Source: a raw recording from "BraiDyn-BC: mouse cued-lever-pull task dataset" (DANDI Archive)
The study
25 water-restricted, head-fixed mice were trained over 15 sessions to pull a lever with the right forelimb within 1 s of a tone and hold it for a water drop. The dataset was collected to relate cortex-wide activity to movement and to behavioural change during learning.

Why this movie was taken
It is one excerpt of many, not chosen for its content. Female VGluT1-Cre::Ai162 mouse VG1-GC#53, 116 days old, awake, training day 6. Dorsal cortex is imaged through the intact skull; GCaMP6s in excitatory neurons reports population calcium, not single cells. Olfactory bulbs at top, visual cortex at bottom, left hemisphere on the left. Left panel: blue-excited fluorescence. Right panel: blue minus violet dF/F (brighter = more active) against each pixel's 25th percentile in the clip, -5.4% to +19.0%; some blood-flow signal remains on vessels. 199 frames, 0 to 59.4 s, 0.3 s apart, each averaging 9 raw frames. Scale not recorded. Tones (0.2 s): 3.8 and 36.6 s (successful pulls; water at 4.7 and 37.3 s), 30.5 s (pull too short), 24.8, 51.1 and 56.9 s (missed). Main lever pulls: 4.4-4.7, 5.2-18.6, 30.9-31.6, 37.1-39.8, 45.3-46.3 s. Licks include 5.0-12.0, 16.9-18.6, 36.9-39.6 and 45.2-46.6 s.

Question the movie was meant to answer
Where and when does cortical activity change, and how does it relate to tones, pulls, licking, water and body movement?

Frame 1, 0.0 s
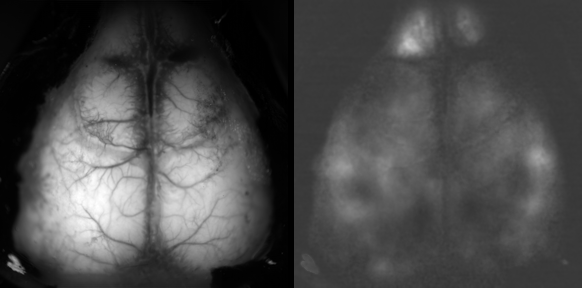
The excitatory neurons of the mouse's dorsal cortex are being watched together, through intact skull, as it waits for a tone. VGluT1-Cre restricts GCaMP6s to glutamatergic cells, so spiking and the calcium entry that follows brighten the sensor, and each point sums the cell bodies and neuropil of many neurons. Dark surface vessels and the midline sinus lie over the two hemispheres, with the olfactory bulbs in front. Motor cortex occupies the front, somatosensory areas the middle and sides, retrosplenial cortex the midline behind, and visual cortex the rear. In other work, left motor and somatosensory cortex drive and monitor the right forelimb, while licking and whisking recruit both hemispheres. The experiment asks how tone, pull, lick and water reshape this activity; GCaMP6s decays over about a second, so closely spaced events will blur together.

No tone or listed pull has occurred, yet the cortex is not silent. The olfactory bulbs are most active, the left more than the right, probably from sniffing or odour input to mitral and tufted cells. Lateral cortex is moderately raised on both sides, possibly whisker or face somatosensory areas, whereas posterior medial cortex is near its baseline. Whisking or arousal could explain this roughly bilateral pattern; gross body movement is unlikely, because the load sensor averages only 0.2 of its session mean over the first 2 s.

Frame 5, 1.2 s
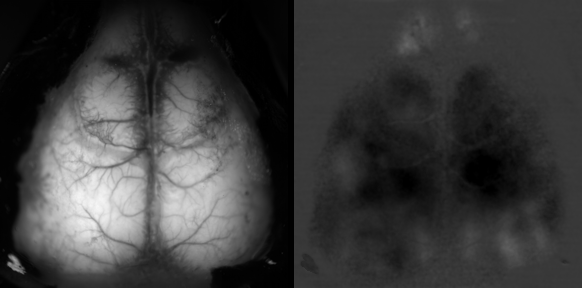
The dorsal cortex is dropping into a quiet, low-calcium state before any tone or listed pull. Frontal motor and lateral somatosensory areas were raised until about 0.3 s, then faded together, and by 1.2 s most of both hemispheres lies below its 25th-percentile level. The deepest troughs are medial, probably over limb and trunk somatosensory cortex, and the right one is darker. A shared loss of excitatory drive, as when a brief whisking or arousal episode ends, would fit: spiking falls and calcium is cleared as GCaMP6s decays. Gross body movement is an unlikely source, because the load sensor stays low. Incompletely corrected blood flow could add to the dip.

The decline is not uniform. The left lateral focus outlasts its neighbours, and the olfactory bulbs stay high until 0.6 s before weakening. Meanwhile right posterior cortex, probably visual areas, brightens from 0.6 to 0.9 s and remains patchily active. This opposite, one-sided change argues against a purely global signal, and may be spontaneous or visually driven.

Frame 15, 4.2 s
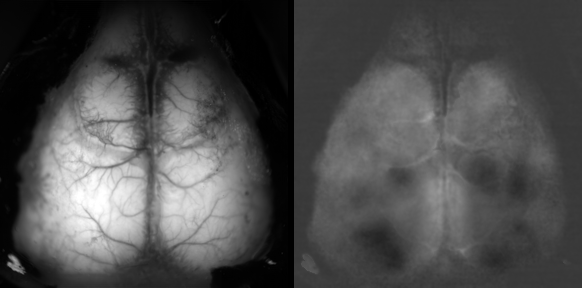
The tone at 3.8 s is followed by a rapid, cortex-wide rise in excitatory activity. By 4.2 s frontal motor areas and lateral somatosensory cortex are raised in both hemispheres, while at 3.6 s much of the lateral cortex was still low. The mouse first touches the lick spout at 4.1 s and its pull starts at 4.4 s, so this probably reflects the tone, arousal and the commands for both licking and pulling, rather than reward, which has not yet come. It is not confined to the left forelimb area, as a purely right-limb command would predict. Paired medial parietal patches, probably limb or trunk somatosensory cortex, and parts of visual cortex lag behind. Bright vessel edges suggest that blood flow adds to the signal.

The quiet state was already breaking up before the tone. Retrosplenial cortex rose from about 2.1 s, dipped for one frame at 3.0 s, and jumped again at 3.3 s together with medial motor cortex, while the lateral trough deepened until about 3.0 s and then partly lifted. This could be waiting-related or spontaneous. The earlier right visual activity faded, so it was transient.

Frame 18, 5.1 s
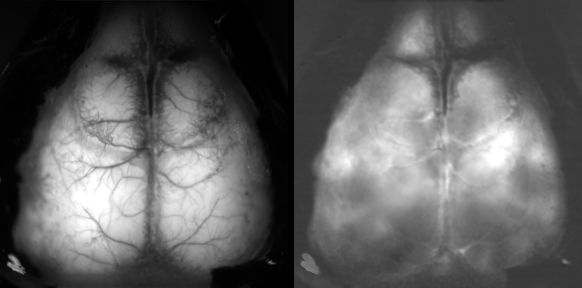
The general response to the tone is becoming a patterned sensorimotor one as the mouse pulls the lever and collects its water. By 4.5 s, within the listed pull, excitatory neurons of central sensorimotor cortex, probably forelimb areas, are raised on both sides, and the low medial parietal patches have largely filled in. This fits motor output plus touch and limb-position feedback. The right focus then outgrows the left and is strongest at 5.1 s. A purely right-forelimb command would favour the left, so the left paw, posture or other body movement is probably contributing; the load sensor supports this, averaging 2.9 times its session mean from 4 to 6 s.

Activity broadens again after water at 4.7 s. Frontal cortex dips slightly at 4.8 s, then rises by 5.1 s together with far-lateral foci on both sides, probably face or mouth somatosensory areas, as the first isolated lick contact (4.1 s) gives way to sustained licking from 5.0 s. The olfactory bulbs, especially the left, rise from 4.8 s, perhaps through sniffing. Visual cortex stays comparatively low. Reward, licking and the next pull, listed from 5.2 s, overlap too closely to separate.

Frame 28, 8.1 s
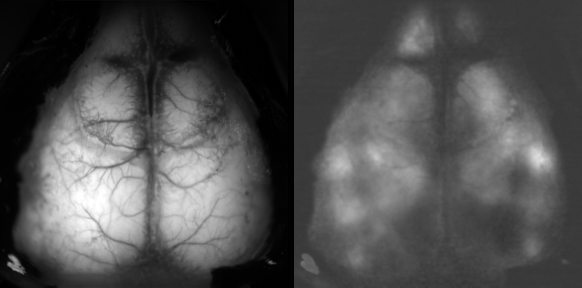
The cortex is settling from a movement-onset surge into a more focal state while the mouse keeps licking and the lever stays pulled. Limb and trunk somatosensory areas peak at 5.4 s, just as the second pull starts, with the left medial parietal patch joining the right central focus. Most of this then fades, falling to about half by 7.2 s. Because the lever is still pulled, these excitatory neurons probably follow starting and adjusting the movement more than static holding, although GCaMP6s decay stretches the fall. Body movement recorded by the load sensor also eases while remaining above its session mean, which fits. The midline signal fades too and is probably largely vascular.

The far-lateral foci, probably mouth or face cortex, hold or regain activity, the right becoming strongest by 7.2 to 8.1 s, and right frontal cortex stays raised. Ongoing licking would explain both. Between lateral and medial foci, probable barrel cortex stays relatively low. Posterolateral foci, perhaps lateral visual areas, sharpen from 6.6 s without a listed trigger. The left olfactory bulb dips at 5.7 s and rebounds by 6.6 s, independently of the cortical decline. A small left forelimb-area focus re-emerges at 8.1 s, possibly a paw adjustment.

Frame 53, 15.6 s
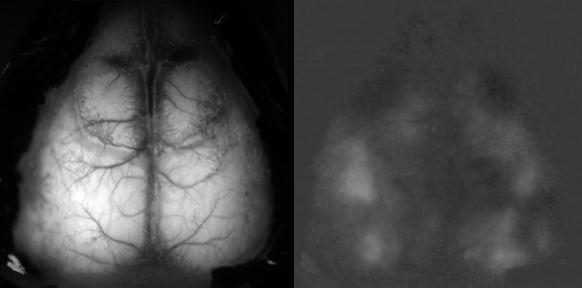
The cortex switches from a licking-related sensorimotor state to a visual one, then quiets. Through 12.0 s, frontal, far-lateral and medial limb or trunk somatosensory areas stay raised on both sides with the olfactory bulbs, while visual cortex is low, the right side dipping deepest at 9.3 to 10.5 s. Listed licking ends at 12.0 s, and by 13.2 s the frontal and medial areas have largely fallen; the bulbs follow, fading out by 14.4 s. The lever is still pulled, so this activity tracks licking and its accompanying body movement and sniffing better than static holding. It also shows that the fade at 7.2 s was only a partial dip.

Excitatory neurons in visual cortex of both hemispheres rise as this drive ends, peak near 14.4 s, stronger on the right, and weaken by 15.6 s. With no listed trigger, this could be release from movement-related suppression, spontaneous activity or visual input. The left lateral focus, probably barrel cortex, strengthens last, perhaps from whisking.

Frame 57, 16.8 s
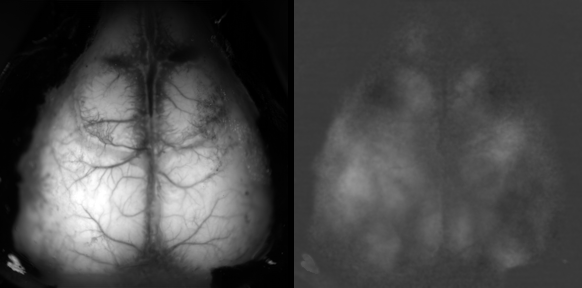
The cortex leaves its quiet state and re-enters a sensorimotor one in two steps. First, excitatory neurons in retrosplenial cortex rise on both sides, faintly at 15.9 s and clearly by 16.5 s, while most motor areas stay low. Then, at 16.8 s, medial frontal motor cortex, right central sensorimotor cortex and left limb or trunk somatosensory cortex rise together within one frame, with a weaker rise in the left olfactory bulb. Licking is listed from 16.9 s, so this is probably its motor command or onset with accompanying body movement; no tone or new water explains it. Retrosplenial activity also led medial motor cortex before the first tone, perhaps marking a change in arousal or preparation.

Right lateral and visual cortex fall by 15.9 s and partly recover at 16.8 s, whereas the left lateral focus persists. That drop is fast for GCaMP6s decay, so blood flow or slight motion may contribute.

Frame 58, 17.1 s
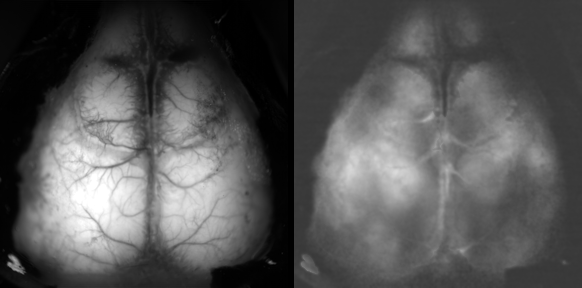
The onset seen at 16.8 s grows within one frame into a broad sensorimotor surge as licking begins (listed from 16.9 s). Excitatory neurons in frontal motor cortex, lateral somatosensory cortex and both olfactory bulbs rise together, which fits a licking command combined with body movement, sniffing and sensory feedback. The strongest activity is in the left hemisphere, in medial limb or trunk cortex and in a lateral focus that has moved forward from probable barrel cortex toward probable mouth or face cortex, where the rise is steepest. Recruitment of mouth cortex fits the lick onset better than whisker input alone. The left forelimb region in front rises almost as much, while right central and lateral areas rise less. Licking alone should be more symmetrical, so right-sided limb or whisker movement probably contributes. The lever is still held, so this could be a paw or posture adjustment.

The paired retrosplenial patches and the right posterior visual focus no longer stand out because the rest of the cortex has overtaken them, not because they have fallen, so the retrosplenial lead lasted about a second. Sharp bright edges along the sinus and its veins appear at the same moment, suggesting blood flow, so part of the global rise may not be calcium.

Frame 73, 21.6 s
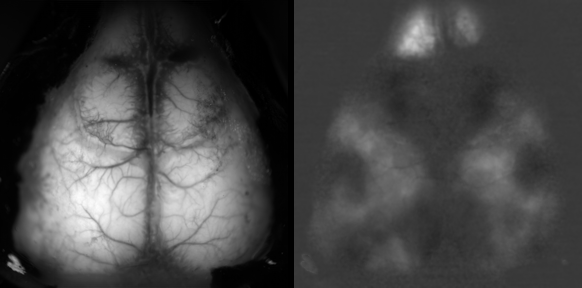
The cortex moves from a licking state through a second, limb-centred phase toward quiet. At 18.0 to 18.6 s the surge sharpens into paired far-lateral foci, probably mouth or face cortex, with frontal motor cortex and limb or trunk somatosensory cortex also high. The far-lateral foci and frontal activity fall by 19.2 s, just after licking and the long lever pull both end at 18.6 s, as expected if they carry licking commands and oral feedback.

Excitatory neurons in medial limb or trunk areas then strengthen again, peaking at 20.1 s, most clearly on the right, with a left focus probably in forelimb cortex. The lever is moved briefly at 19.4 and 19.7 s and the load sensor averages 2.4 times its session mean from 18 to 20 s, so this phase probably reflects paw repositioning and body movement around lever release, with their sensory feedback. These areas fade by 21.6 s, while frontal cortex and probable barrel cortex are already low.

The olfactory bulbs, especially the left, instead climb to a peak at 21.3 s and are still strongly active three seconds after licking. Continued sniffing or odour input could sustain them, which weakens the earlier link between bulb activity and licking.

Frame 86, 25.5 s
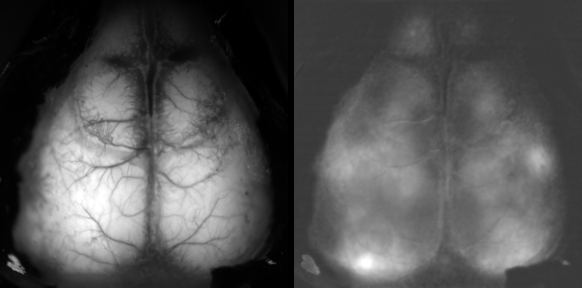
The cortex passes from limb-related activity through near-silence into a whisker-and-visual state, then responds broadly as the mouse hears a tone and licks without pulling. Medial limb or trunk areas outlast their neighbours at 22.2 s but are nearly gone by 22.8 s. The olfactory bulbs fade with them and stay low until after the tone, perhaps because sniffing subsides.

Excitatory neurons in probable barrel cortex then rise on both sides from 23.4 s, joined by 24.0 s by paired medial frontal motor patches and posterior visual cortex. Whisking during quiet waiting could link the first two; visual cortex again rises when limb activity is low, as at 14.4 s.

At 24.9 s, just after the 24.8 s tone, little has changed beyond a small retrosplenial rise. By 25.5 s frontal, somatosensory and visual areas and the bulbs have risen, including medial limb areas. The lick sensor records contacts from 25.1 s, so the mouse missed the pull but not the cue, and licking with its orofacial and postural movement is the likeliest driver; sound and arousal may add. No main pull or water is listed, so the broad response needs neither. Bright vessel edges again suggest some blood-flow contribution.

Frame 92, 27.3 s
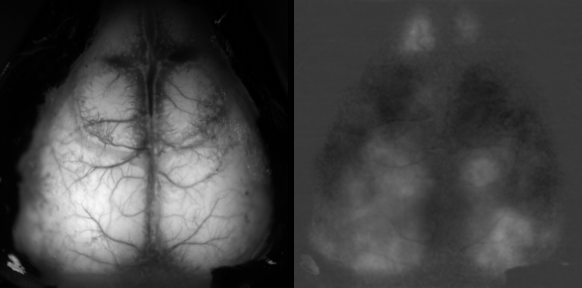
The response to the missed tone breaks into a sequence, then gives way to motor quiet. Far-lateral foci, probably face or mouth cortex, and frontal motor patches peak first, at 25.8 s, as licking (listed 25.1 to 25.7 s) ends, alongside a strong left posterior visual focus. Excitatory neurons in medial limb or trunk cortex follow, with the compact right focus peaking at 26.1 to 26.4 s and the left staying broader and weaker. This order suggests that lick commands and oral feedback are followed by a left-sided limb or posture adjustment and its sensory feedback, without a listed pull. The vessel edges fade by 26.1 s while the foci persist, so these foci are probably neural.

The olfactory bulbs peak later, near 26.4 to 26.7 s, perhaps with sniffing. Frontal cortex then drops below its baseline level on both sides by 27.3 s, and retrosplenial cortex is low too, as shared drive ends. The left visual focus fades while a smaller right one holds nearly steady to 27.3 s, so visual activity again outlasts motor activity, possibly spontaneously.

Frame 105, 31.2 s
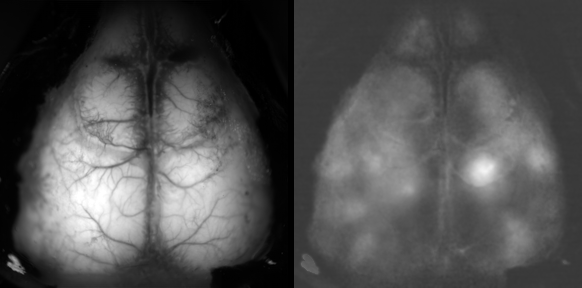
The cortex stays mostly quiet for three seconds, then mounts a strong sensorimotor response as the mouse licks and makes its too-short pull. Lateral areas sink deepest near 27.9 s, and a weak frontal and posterior rise at 29.4 s has mostly faded by 30.0 s. The medial limb or trunk response contracts to two small paired foci, the left more persistent, perhaps reflecting maintained posture or sensory input. The olfactory bulbs vanish by 28.5 s, peak again near 29.7 s and weaken while motor cortex stays quiet, supporting an independent sniffing or odour drive.

At 30.6 s, just after the tone, little has changed. By 31.2 s, during the pull, excitatory neurons rise widely, most strongly in right medial limb cortex, with weaker left limb and bilateral far-lateral foci. Lick contacts are recorded from 30.8 s, just before the pull (30.9 s), and would explain the far-lateral foci, probably mouth or face cortex. The same right limb focus followed the missed tone, so left-limb bracing or a posture adjustment is likelier than the right-forelimb command alone. No water was delivered, so reward is not required. Bright vessel edges suggest some blood-flow contribution.

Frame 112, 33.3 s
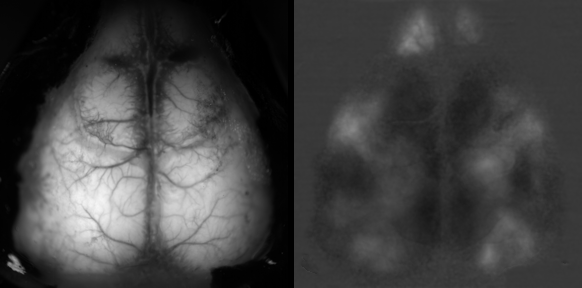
The cortex finishes its response to the failed pull, with left forelimb activity following the right limb focus, then falls quiet without reward. The right medial limb focus is already strong at 31.2 to 31.5 s, while excitatory neurons in left central sensorimotor cortex, probably forelimb areas, peak at 31.8 s, just after the lever pull and licking end at 31.6 s. This fits right-paw movement and its feedback, including release, with GCaMP6s lag making the phases hard to separate. A brief further lever movement at 32.1 s, while limb areas on both sides are still high, shows that the paw has not settled. The left side therefore does respond to this pull, but later than the probable bracing or posture signal on the right.

Frontal and far-lateral areas fade by 32.4 s, limb areas more slowly. By 33.3 s medial frontal, retrosplenial and probable barrel cortex lie below baseline, so shared drive has ended. Anterolateral foci persist, the left most clearly, perhaps mouth or jaw cortex, though lick contacts have stopped. Right visual cortex stays active, and the left bulb strengthens to 32.7 s as motor areas quiet, again suggesting separate sniffing or odour drive.

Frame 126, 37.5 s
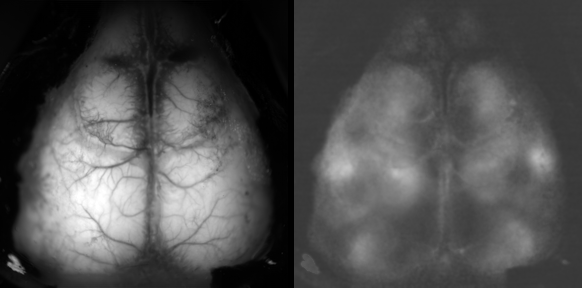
The cortex falls into its visual-dominant waiting state, then the rewarded tone brings back a sensorimotor response, this time led by left limb cortex. By 33.9 s the mouth and limb foci have nearly gone. Visual cortex strengthens on both sides, most on the right, near 35.4 s, again when limb areas are low. Meanwhile the olfactory bulbs sink below baseline, perhaps as sniffing subsides. Weak medial frontal activity from 34.8 s and probable barrel cortex activity by 36.0 s could reflect whisking while waiting.

At 36.9 s, after the 36.6 s tone and around lick onset, excitatory neurons rise broadly but weakly, filling the limb-area troughs. By 37.5 s, with the pull under way and water just delivered, left medial limb cortex and paired far-lateral mouth or face foci are strongest, with frontal cortex high on both sides. This fits right-limb movement plus licking. Limb-area lateralisation thus varies between pulls, so the earlier right-sided bias is not a fixed pull signature. Bright sinus edges suggest some motion or blood-flow contribution.

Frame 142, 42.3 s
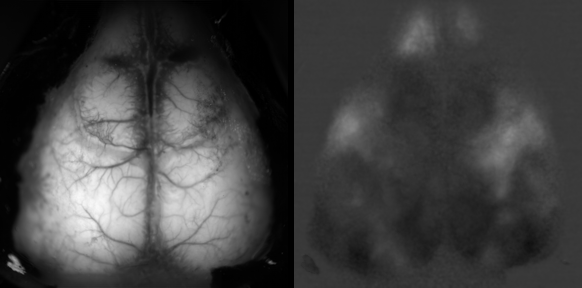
The cortex moves from the rewarded pull into a longer limb-centred phase that outlasts both the lever hold and listed licking. By 38.4 s the strongest activity shifts from left medial limb cortex and the far-lateral mouth or face foci to right central sensorimotor cortex, while the left limb area stays broadly active. Limb dominance thus switches sides within a single pull, probably as bracing or a left-paw adjustment joins the right-limb movement. Frontal activity fades by 40.8 s, after licking ends at 39.6 s, but limb areas remain active through 41.4 s. Left forelimb cortex sinks after release (39.8 s), then more than doubles to a second peak near 41.1 s, as the lever moves briefly again at 41.2 s; the right paw is probably being repositioned. The load sensor stays about twice its session mean from 38 to 42 s, so continuing body movement and its feedback explain this phase well.

By 42.3 s medial limb activity has collapsed, faster on the left, leaving anterolateral foci, perhaps jaw or mouth cortex. The bulbs rise by 38.4 s, peak near 40.8 s, then weaken, perhaps with sniffing. Visual cortex sinks below baseline, deepest on the right, and has not rebounded by 42.3 s, so waning limb drive does not immediately release it.

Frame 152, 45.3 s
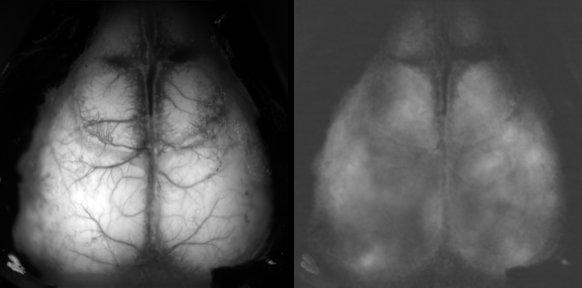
The cortex passes through its visual-and-whisker waiting state, then surges as the mouse pulls and licks without a tone. Visual cortex rebounds on both sides by 42.9 s, so its lag behind waning limb drive was brief; the right side is strongest at 43.8 s. The anterolateral foci, perhaps jaw or mouth cortex, fade by then, and the bulbs sink below baseline by 44.4 s, perhaps as sniffing subsides.

Excitatory neurons in probable barrel cortex rise by 44.4 s, joined at 44.7 s by paired medial frontal motor patches. This precedes the listed lick (45.2 s) and pull (45.3 s), so whisking or preparation could explain it, although similar activity preceded the missed tone without a pull.

By 45.3 s frontal, far-lateral, right central and left retrosplenial areas and the bulbs have risen. Self-initiated movement and arousal can therefore produce a broad response without sound or water. Some of the uniform rise may be motion or blood flow.

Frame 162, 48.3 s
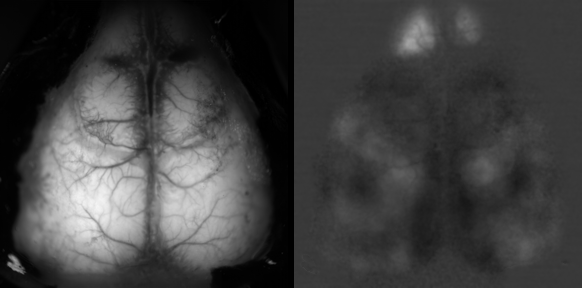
The broad surge sharpens into limb, mouth and frontal motor foci as the mouse pulls and licks without a tone, then collapses. Excitatory neurons in right medial limb cortex, the far-lateral mouth or face areas and frontal cortex rise together by 45.9 s and stay strong to 46.8 s, with the right side dominant. No water is listed, so neither sound nor reward is needed for the full pattern. The right limb focus resembles that of the failed pull, again suggesting left-paw bracing.

Frontal and far-lateral activity falls by 47.4 s, soon after the pull (46.3 s) and licking (46.6 s) end. Limb areas outlast it, including a left band, probably forelimb cortex, that stands out after release, as at 31.8 s; release or repositioning feedback could sustain it. By 48.3 s only weak limb traces remain, while frontal, retrosplenial and probable barrel cortex are below baseline, perhaps with some blood-flow contribution. The bulbs peak late, near 47.4 to 47.7 s, and stay active, consistent with separate sniffing or odour drive.

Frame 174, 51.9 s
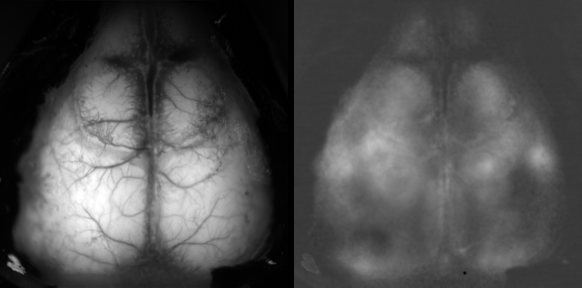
Posterior cortex fires a brief bilateral burst, the cortex sinks into a deep trough, and retrosplenial cortex then leads it into a broad response as the mouse licks after another missed tone. At 48.9 s visual and posterior retrosplenial cortex jump within one frame to their brightest yet, most on the right, without a listed event or much body movement. Frontal and somatosensory cortex do not join, so a field-wide light change is unlikely, and spontaneous synchronous firing or a visual input fits better. By 49.5 s the signal has largely collapsed, faster than GCaMP6s decay readily allows, so blood flow or inhibition may deepen the fall. Lateral somatosensory and visual areas lie far below baseline by 50.1 s, perhaps through suppression or uncorrected blood flow, while the bulbs fade.

Excitatory neurons in both retrosplenial areas rise by 50.7 s, before the 51.1 s tone, and strengthen by 51.3 s as frontal cortex joins. This repeats their lead at 16.5 s and may mark arousal or preparation. By 51.9 s left central, right limb and far-lateral foci are active. Licking is recorded from 51.4 s without a main pull or water, so lick commands, oral feedback and accompanying posture changes are the likeliest cause.

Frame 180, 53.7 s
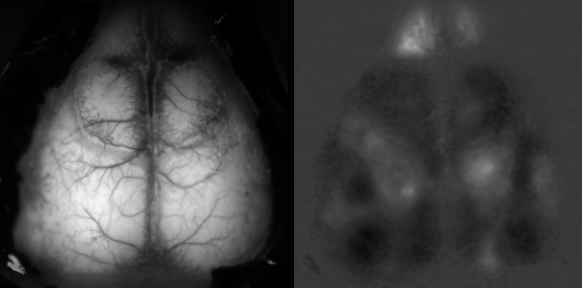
The cortex repeats the sequence that followed the earlier missed tone, then shuts down from the front. Frontal motor cortex and the far-lateral foci, probably mouth or face cortex, peak at 52.2 s, about 1 s after the tone and as licking (51.4 to 52.2 s) ends. Excitatory neurons in limb and trunk somatosensory cortex peak at 52.5 s on both sides, and the olfactory bulbs near 53.1 s. This similar order and timing, again with licking but without a listed pull or water, suggest a stereotyped reaction: licking, then posture or limb adjustment with sensory feedback, then perhaps sniffing. Unlike the earlier miss, left limb cortex responds as strongly as the right, with its maximum in the probable forelimb area.

Frontal cortex fades by 53.1 s and lies below baseline by 53.4 s, while limb areas decline slowly to a right focus and a small left medial one, perhaps hindlimb or trunk feedback. Probable barrel and much of visual cortex form deep troughs by 53.7 s, sparing a right medial posterior streak; reduced drive or uncorrected blood flow could contribute. The retrosplenial lead had already ended by 52.2 s.

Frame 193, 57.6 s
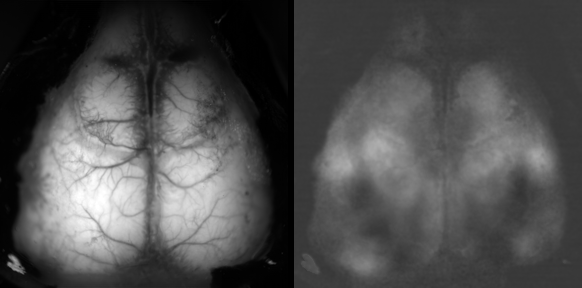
The cortex sinks into a second deep trough, and retrosplenial cortex again leads it out, into a broad response as the mouse licks after a third missed tone. Limb foci shrink and are almost gone by 54.9 s, the right outlasting the left, as posture or limb feedback ends. The bulbs fade below baseline, perhaps as sniffing subsides. By 55.8 s somatosensory and visual areas on both sides are far below baseline, sparing the midline and anterolateral frontal cortex; reduced excitatory drive or uncorrected blood flow could explain this.

Excitatory neurons in both retrosplenial areas rise clearly by 56.4 s, before the 56.9 s tone, so that tone cannot be the cause. A shift in arousal remains plausible, and the repeated misses show that this lead does not ensure a pull. By 57.6 s frontal, far-lateral and left central sensorimotor cortex, probably forelimb, surge while the retrosplenial contrast fades and probable barrel cortex stays low. Licking is recorded from 57.4 s and would explain the far-lateral and frontal activity. The left forelimb bias, without a main pull, may reflect a small or aborted right-paw movement that the lever did not register.

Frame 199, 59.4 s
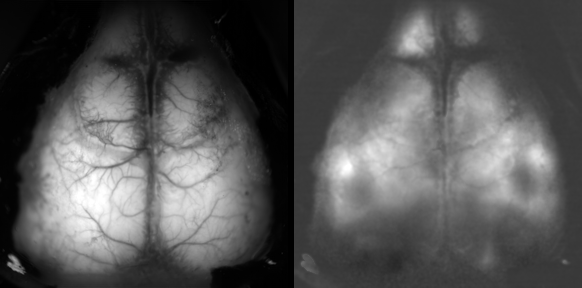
The cortex repeats the first step of its missed-tone response, then departs from the earlier pattern with a second, broader surge. Excitatory neurons in the far-lateral areas, probably mouth or face cortex, and a right frontal motor focus peak near 58.2 s, about 1.3 s after the tone and as licking (57.4 to 58.2 s) ends, while left central cortex is already active. These foci weaken by 58.8 s, instead of giving way to a compact limb peak as after the other misses. From 59.1 s frontal, central and limb areas rise again on both sides. The mouse touches the spout once more at 59.2 s and the load sensor averages 1.9 times its session mean from 58 to 60 s, so renewed licking and body movement are the likely source, since no main pull or water is listed. Bright sinus and vein edges at 59.1 s suggest blood flow, but they weaken by 59.4 s as the broad activity grows, favouring a neural contribution.

The olfactory bulbs climb from 57.9 s and peak about 2 s after the tone, as at 53.1 s, supporting delayed sniffing. Visual foci fade by 58.5 s and posterior cortex stays low, again opposite to sensorimotor drive.

